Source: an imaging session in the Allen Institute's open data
# A small shift of gaze changes which cells speak for a picture

Almost every time this mouse began to run, its eye jumped an estimated six degrees to one side, and it stayed on that side until the run ended. That is little for an animal with coarse vision. Yet for some excitatory cells in the upper layers of its primary visual cortex, it was the difference between a strong response and none. Most of the cells that running appeared to suppress also went quiet when the eye moved and the legs did not. And a flick of the eye between two showings of the same picture raised the cortical response almost as much as a different picture did.

These cells seem to follow closely where the image falls on the retina, and where it fell a moment before. In a few of the best-driven, much of what looks like noise or arousal is the eye.

## The circuit and the experiment

Primary visual cortex receives the retinal image by way of the thalamus. Its layer 2/3 pyramidal cells each respond to particular patterns in a small patch of the visual field, the receptive field, and pass the result to higher visual areas. They also receive signals about movement and arousal.

Here 167 excitatory cells were imaged 175 micrometres below the surface in one four-month-old male mouse. They carried the calcium indicator GCaMP6f, which brightens when a cell fires. "Activity" below means the summed size of detected calcium events, a measure that favours bursts over single spikes. Some of the "cells", including about a quarter of the best-driven, are small and may be dendrites, as described near the end.

The mouse had been trained to lick when a repeatedly flashed photograph changed. On this day it only watched, head fixed, free to run on a disc, with no spout and no reward. The eight photographs were not its training set, and it had seen them in three earlier sessions. For an hour a picture appeared for a quarter of a second every three-quarters of a second. The picture changed 356 times, and 189 flashes were left out. Five minutes of grey screen came before and after, and a short film, shown ten times, ended the session.

Angles assume a standard eye size and are probably too small: calibrated eye jumps in other head-fixed mice average about 11 degrees (Miura and Scanziani, 2022), twice the typical size estimated here. Ranges in brackets and error bars are 95% confidence intervals.

## A few cells carry each picture

The code was sparse, as is usual in this layer. An average flash brought a detectable event in 3.4 of the 167 cells, against 1.6 in the same time on a grey screen. Although 128 cells had some preference among the pictures, only 44 were well driven, meaning that they answered some picture on at least 8% of its flashes and well above their background rate. Of these, 36 were driven by just one picture. The 44 supplied 70% of the activity during flashes. From the whole population, a simple decoder named the picture on 69% of flashes it had not been trained on, against 12.5% by chance.

The quiet majority were not blind. The film roughly doubled total activity, and 85 of the 123 poorly driven cells followed it repeatably. How active a cell was during the pictures said almost nothing about how active it was during the film (rank correlation 0.10). Most likely, eight still images simply miss the features that most cells need.

## Cells are tuned to where the eye points

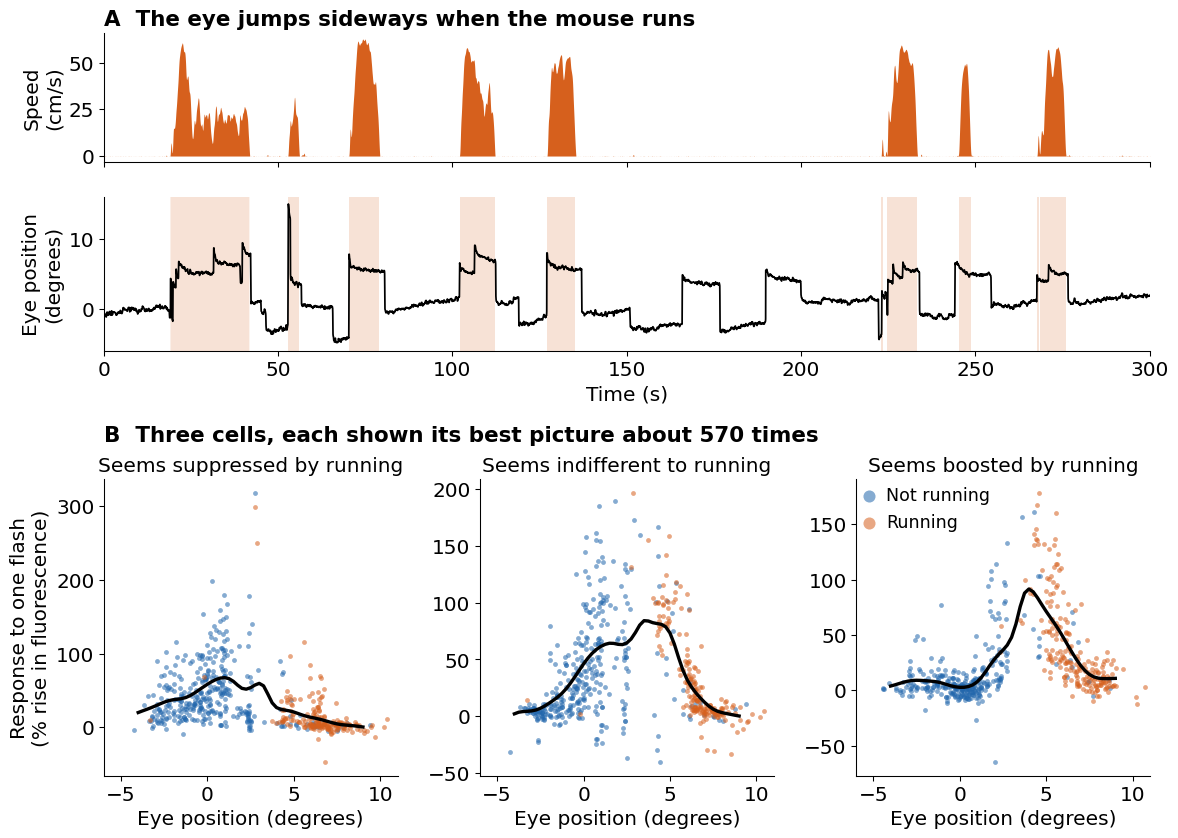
The mouse ran during 36% of the flashes, typically at 30 centimetres per second, with its pupil 27% wider than at rest. In 70 of 73 running starts the eye moved the same way, by a median of 6 degrees, in a saccade (a rapid eye jump) that coincided with the first steps. It moved back at 62 of 65 stops. Between saccades the resting eye crept at about a tenth of a degree per second. The session held 579 saccades in all, with a median size of 5 degrees.

In 31 of the 44 well-driven cells, eye position helped predict the response to the preferred picture on held-out trials, beyond what running, pupil size, repetition and time in the session could do. On average, eye position uniquely explained 6% of the flash-to-flash variance, and running and pupil together uniquely explained 2%. The effect was very uneven: 2.5% in the median cell, but 29%, 47% and 58% in the top three.

In the six most sensitive cells, the response stayed above half its peak over only about 3 to 5 degrees of eye position, less than the jump at the start of a run. One answered 73% of flashes when the eye was near its best position, and none when the eye was more than 4.5 degrees away. The three cells in the figure responded 0.3, 0.9 and 3.1 times as strongly during running as at rest. They would ordinarily be classed as suppressed, indifferent and boosted. All three have a hill of sensitivity, each covering a different stretch of the eye's path.

Running is not needed for this tuning. With the mouse standing still, the small wanderings of the resting eye mattered in 18 of 36 testable cells. Nor did the cells slide out of focus: the resting brightness of the six differed by about 1% between good and bad eye positions, and allowing for brain motion changed nothing.

The probable mechanism is plain geometry. When the eye turns, a receptive field slides across the photograph, and the edge or texture that excited the cell falls out of register. A high firing threshold would sharpen a modest loss of input into silence. The alternative is an internal eye-position signal that scales each cell up or down. That predicts the same preferred direction for every picture, and 21 cells that could be tested with two pictures showed no clear agreement. Receptive fields were not mapped, so the geometric account remains an inference.

## Running raises the total, and the eye helps pick the cells

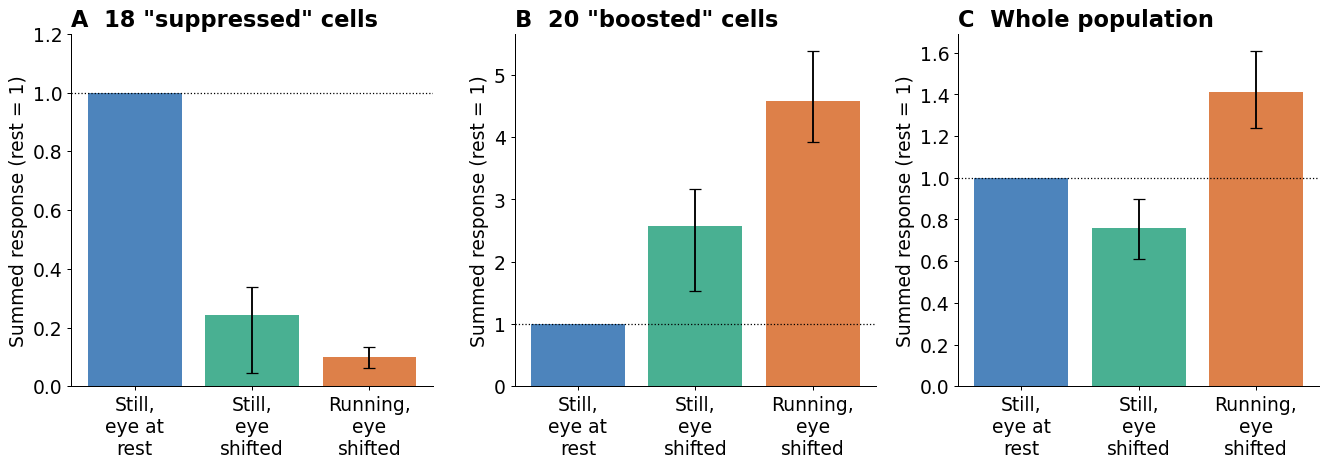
Taken at face value, running split the well-driven cells in two: 20 responded significantly more and 18 significantly less. That suggests two classes of cell with opposite modulatory input. But the mouse supplied a natural control. On 181 flashes, about two dozen per picture, it stood still with its eye held most of the way to the running position and its pupil no wider than at rest. Flashes close to a saccade are set aside here, because saccades have an effect of their own.

The 18 "suppressed" cells fell to 10% of their resting response during running. They fell to 24% with the eye shift alone, and 17 of the 18 declined. Once eye position was allowed for, only three were still significantly suppressed by running, although single-cell estimates are loose. The eye explained less of the boost. The 20 "boosted" cells rose 4.6-fold during running and 2.6-fold with the eye shift alone, and 13 remained significantly boosted when eye position was allowed for.

In the population as a whole, eye and legs pulled in opposite directions. The eye shift alone lowered total activity to 0.76 times the resting level (0.61 to 0.90), so the cells that took over only partly replaced those that dropped out. Running raised the total to 1.4 times the resting level (1.2 to 1.6), or 1.8 times that of the still mouse with its eye shifted (1.5 to 2.7). The running boost appeared in every third of the hour. It needed something to look at: on the grey screen, activity during running was 1.04 times that at rest (0.84 to 1.25). A wide pupil alone did not reproduce it either. In the still mouse, responses were, if anything, smaller when the pupil was widest.

The exchange of cells has a cost for any fixed reader of this patch. A decoder trained on the resting mouse named 68% of pictures at rest, but only about 45% when the eye shifted without running. One trained during running scored 82% during running, 43% at rest and about 55% with the eye shift alone. Running thus made the pictures easier to tell apart, but with a partly different set of cells, and the eye accounts for only part of that difference.

Other work has shown that running amplifies visual responses in these cells while having little effect on them in darkness (Pakan and colleagues, 2016). The amplification here fits that picture and probably comes from neuromodulators and altered local inhibition. What this session adds is that most apparent suppression needs no suppressive signal from running itself.

## The change response mostly fades in one flash

A different picture evoked 2.1 times the activity of a plain repeat of that same picture (1.9 to 2.4). By its second flash the ratio was down to 1.1. The enhancement was similar during running and rest. The mouse itself showed little interest in changes: its pupil widened no more clearly than after repeats, and a saccade followed 17% of changes and 18% of repeats.

No cell responded reliably to an omitted flash. Activity in the gap was only about 60% of that on a steady grey screen. The flash after the gap, however, was 1.5 times the usual size. All this is what one expects if the inputs a picture uses weaken with use and recover with time. Hu and colleagues (2021) showed that a network with such depressing synapses can solve this task and makes mouse-like errors. Here the enhancement needed neither a reward nor a lick.

Not every cell took part. The 31 well-driven cells that fired mainly while the picture was on peaked about 0.18 seconds after its onset, and their median change response was 1.9 times their repeat response, though about a fifth showed no enhancement. Eight others fired almost only after the picture had gone, peaking at about 0.34 seconds. Their median ratio was 0.8. A guess is that these cells fire on release from inhibition, so that they do not inherit the fatigue of the excitatory pathway. But they may not be a true class: four more cells that peaked just as late, two of them probably dendrites, had ratios of about 3 to 4.

## A saccade makes an old picture look new

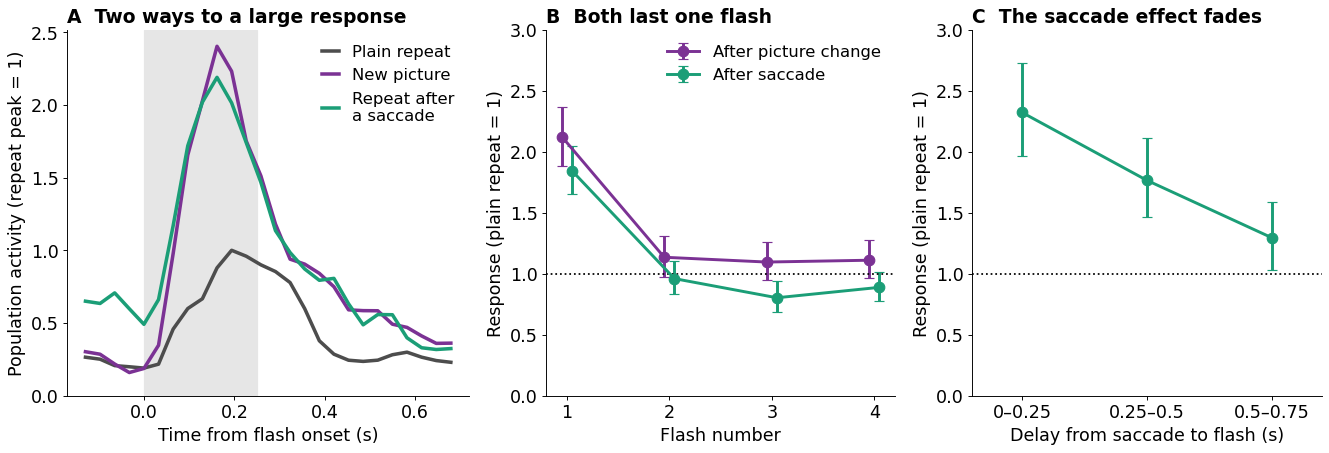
If the memory of the last picture lives in inputs tied to places on the retina, moving the eye should defeat it. The same photograph would land on fresh synapses. The cells behaved much as this predicts. On 288 occasions a saccade fell between the onsets of two identical flashes, and the second evoked 1.8 times the normal activity (1.6 to 2.1). A plain repeat recruited 2.7 cells, a real change 5.3, and a repeat after a saccade 5.8. One flash later the enhancement was gone.

The extra activity depended on the picture. Its pattern across cells resembled the extra activity caused by a real change to that picture (correlation 0.48) and not to other pictures (0.06). The imitation was incomplete, however: well-driven cells shown their best picture gained 1.5-fold from a saccade and 2.0-fold from a change. In the whole population, saccades under 3.5 degrees gave a ratio of 1.5, while larger ones gave 2.1. The effect was strong in a mouse that stayed still (2.4) and survived when the pupil did not dilate (1.8). A saccade and a real change together gave 2.5, short of the 3.9 expected if the two multiplied but not clearly different from the 3.0 expected if they simply added.

Fresh synapses cannot be the whole story. On the grey screen, saccades by themselves raised activity 2.7-fold for half a second and significantly excited 32 cells. One of these fired after 36 of 48 saccades toward the running position and only 3 of 30 the other way. Simply added to a flash response, this burst could supply about half of the extra activity. The enhancement also shrank with the delay between saccade and flash, from 2.3 to 1.3, though the delays are approximate because the eye camera's clock slipped. With the burst subtracted, about 1.4 remained at each delay. The enhancement was larger for saccades toward the resting position (2.4) than away from it (1.5), and weak for the smaller saccades made in mid-run (1.2).

Mouse visual cortex is known to receive a direction-specific, non-visual saccade signal from the pulvinar nucleus of the thalamus (Miura and Scanziani, 2022). The grey-screen burst may be that signal, or a response to the screen's edges moving across the retina. Yet the remaining cells, without those 32, still showed a 1.9-fold enhancement. The best reading is that a brief saccade signal and a release from adaptation act together.

Either way, this circuit's change signal is ambiguous. A detector trained on these cells, and set to fire on 10% of plain repeats, caught 49% of real changes. It also fired on 35% of repeats that followed a saccade. The two events were partly distinguishable from the pattern of active cells, so later areas might still separate them. One testable guess is that mice performing the task make more false licks just after their own eye movements.

## Shared variability is weak, with a few tight partnerships

Apart from their picture preferences, cells produced their events almost independently. The mean correlation of flash-to-flash fluctuations was 0.02, and the strongest population-wide pattern held 3% of the variance, against 0.8% in shuffled data. Fluorescence itself, which includes smaller signals and some shared background, was more correlated (0.09). Cells 20 to 50 micrometres apart were about twice as correlated as cells over 200 micrometres apart, though stray light between neighbours may contribute.

Some apparent relationships came from the animal's behaviour. Six pairs that liked the same picture seemed to compete, with a mean correlation of −0.19. This fell to −0.01 once running, pupil, eye position and recent events were allowed for. Another pair's correlation fell from 0.40 to 0.11.

A few partnerships survived. Two cells about 240 micrometres apart kept a correlation of 0.43 during their shared picture, and it was present in both halves of the hour. Both were almost silent on the grey screen, so whether they are linked without a stimulus is unknown. One of the two had a different distant partner during a different picture (0.38). Such cells may share feature-specific input or excite one another, although eye movements too fine to measure could also link them.

## Some "cells" are probably dendrites firing giant events

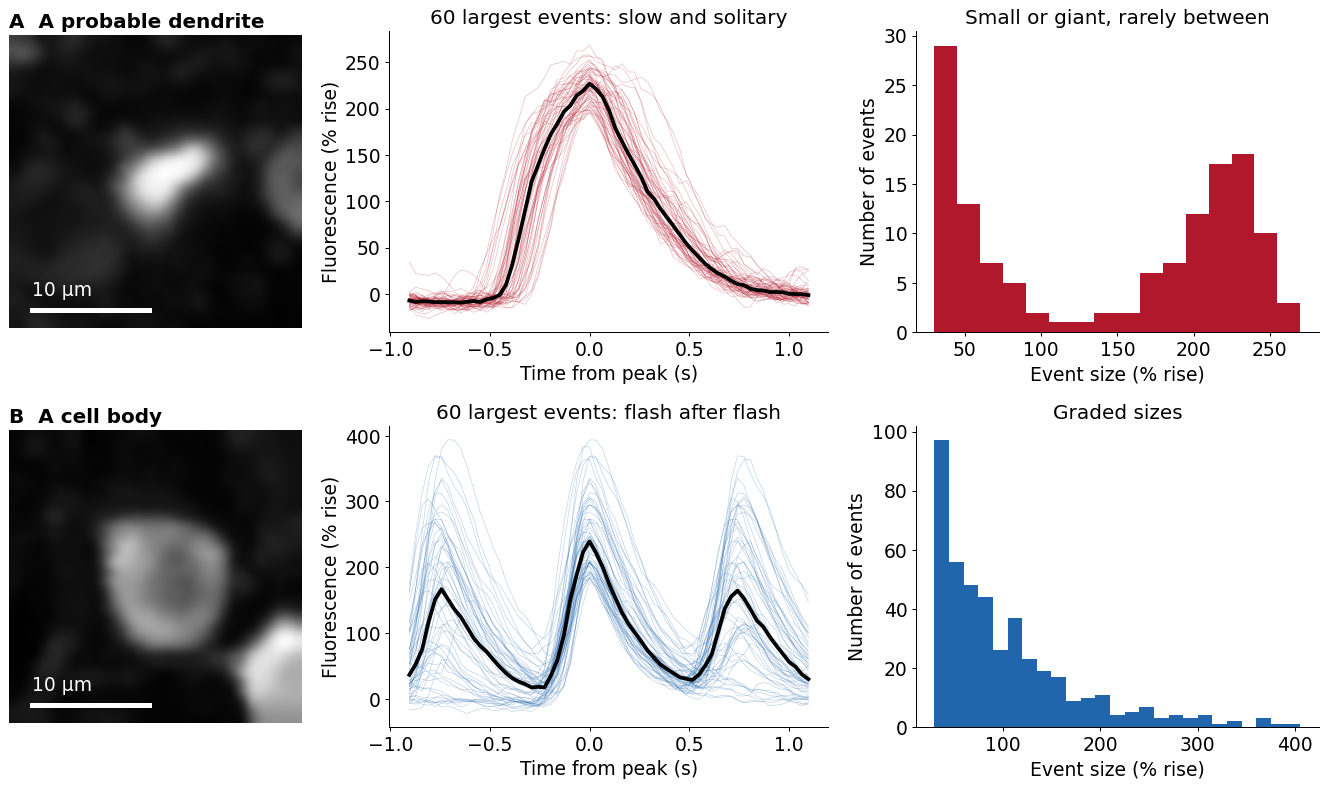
The most unusual signals came from a handful of bright spots with no dark nucleus. The three most active were only 5 to 6 micrometres across, about half the width of a cell body. Each produced 67 to 78 giant events during the session, averaging a 180 to 250% rise in fluorescence. These climbed for about 0.4 seconds, longer than a flash lasts. They were 0.6 to 0.7 seconds wide at half height, twice the width of a typical cell's largest events. In the clearest case the sizes fell into two groups: 54 small events, 74 giant ones and only 7 in between.

The giant events were private. The three spots rarely fired together, and the background glow of the field barely changed, which argues against brain motion or seizure-like discharges. One spot was also sharply selective: 61 of its 69 giant events in the picture hour came during a single photograph. About 40% came on the first two flashes after a change, which made up only 16% of flashes. The other two spots gave only about 35 to 45% of their giant events to their best picture.

These are probably the rising dendrites of deeper pyramidal cells, cut in cross-section. Layer 5 cells in this area are known to have active dendrites that turn coincident inputs into bursts of firing (Shai and colleagues, 2015). Regenerative calcium spikes with sustained bursting would explain the all-or-none size, though saturation of the indicator could also cap it. If so, deep cells sometimes turn a quarter-second picture into a longer and highly stereotyped signal. The effects of picture changes and saccades do not depend on such structures: with all small profiles left out, both were still about 1.7-fold.

## What carries beyond this mouse

Sparse responses, amplification by running and adaptation to repeats are established features of this circuit. The narrow tuning to eye position, the exchange of cells at each run, and the saccade's imitation of a change come from one field of view in one animal, and they rest on movements the mouse chose to make. Shifting the picture by the size of a saccade between flashes while the eye is still would test them directly. If the account given here is right, that should quieten the "running-suppressed" cells and evoke part of a change response to a picture that is otherwise the same.

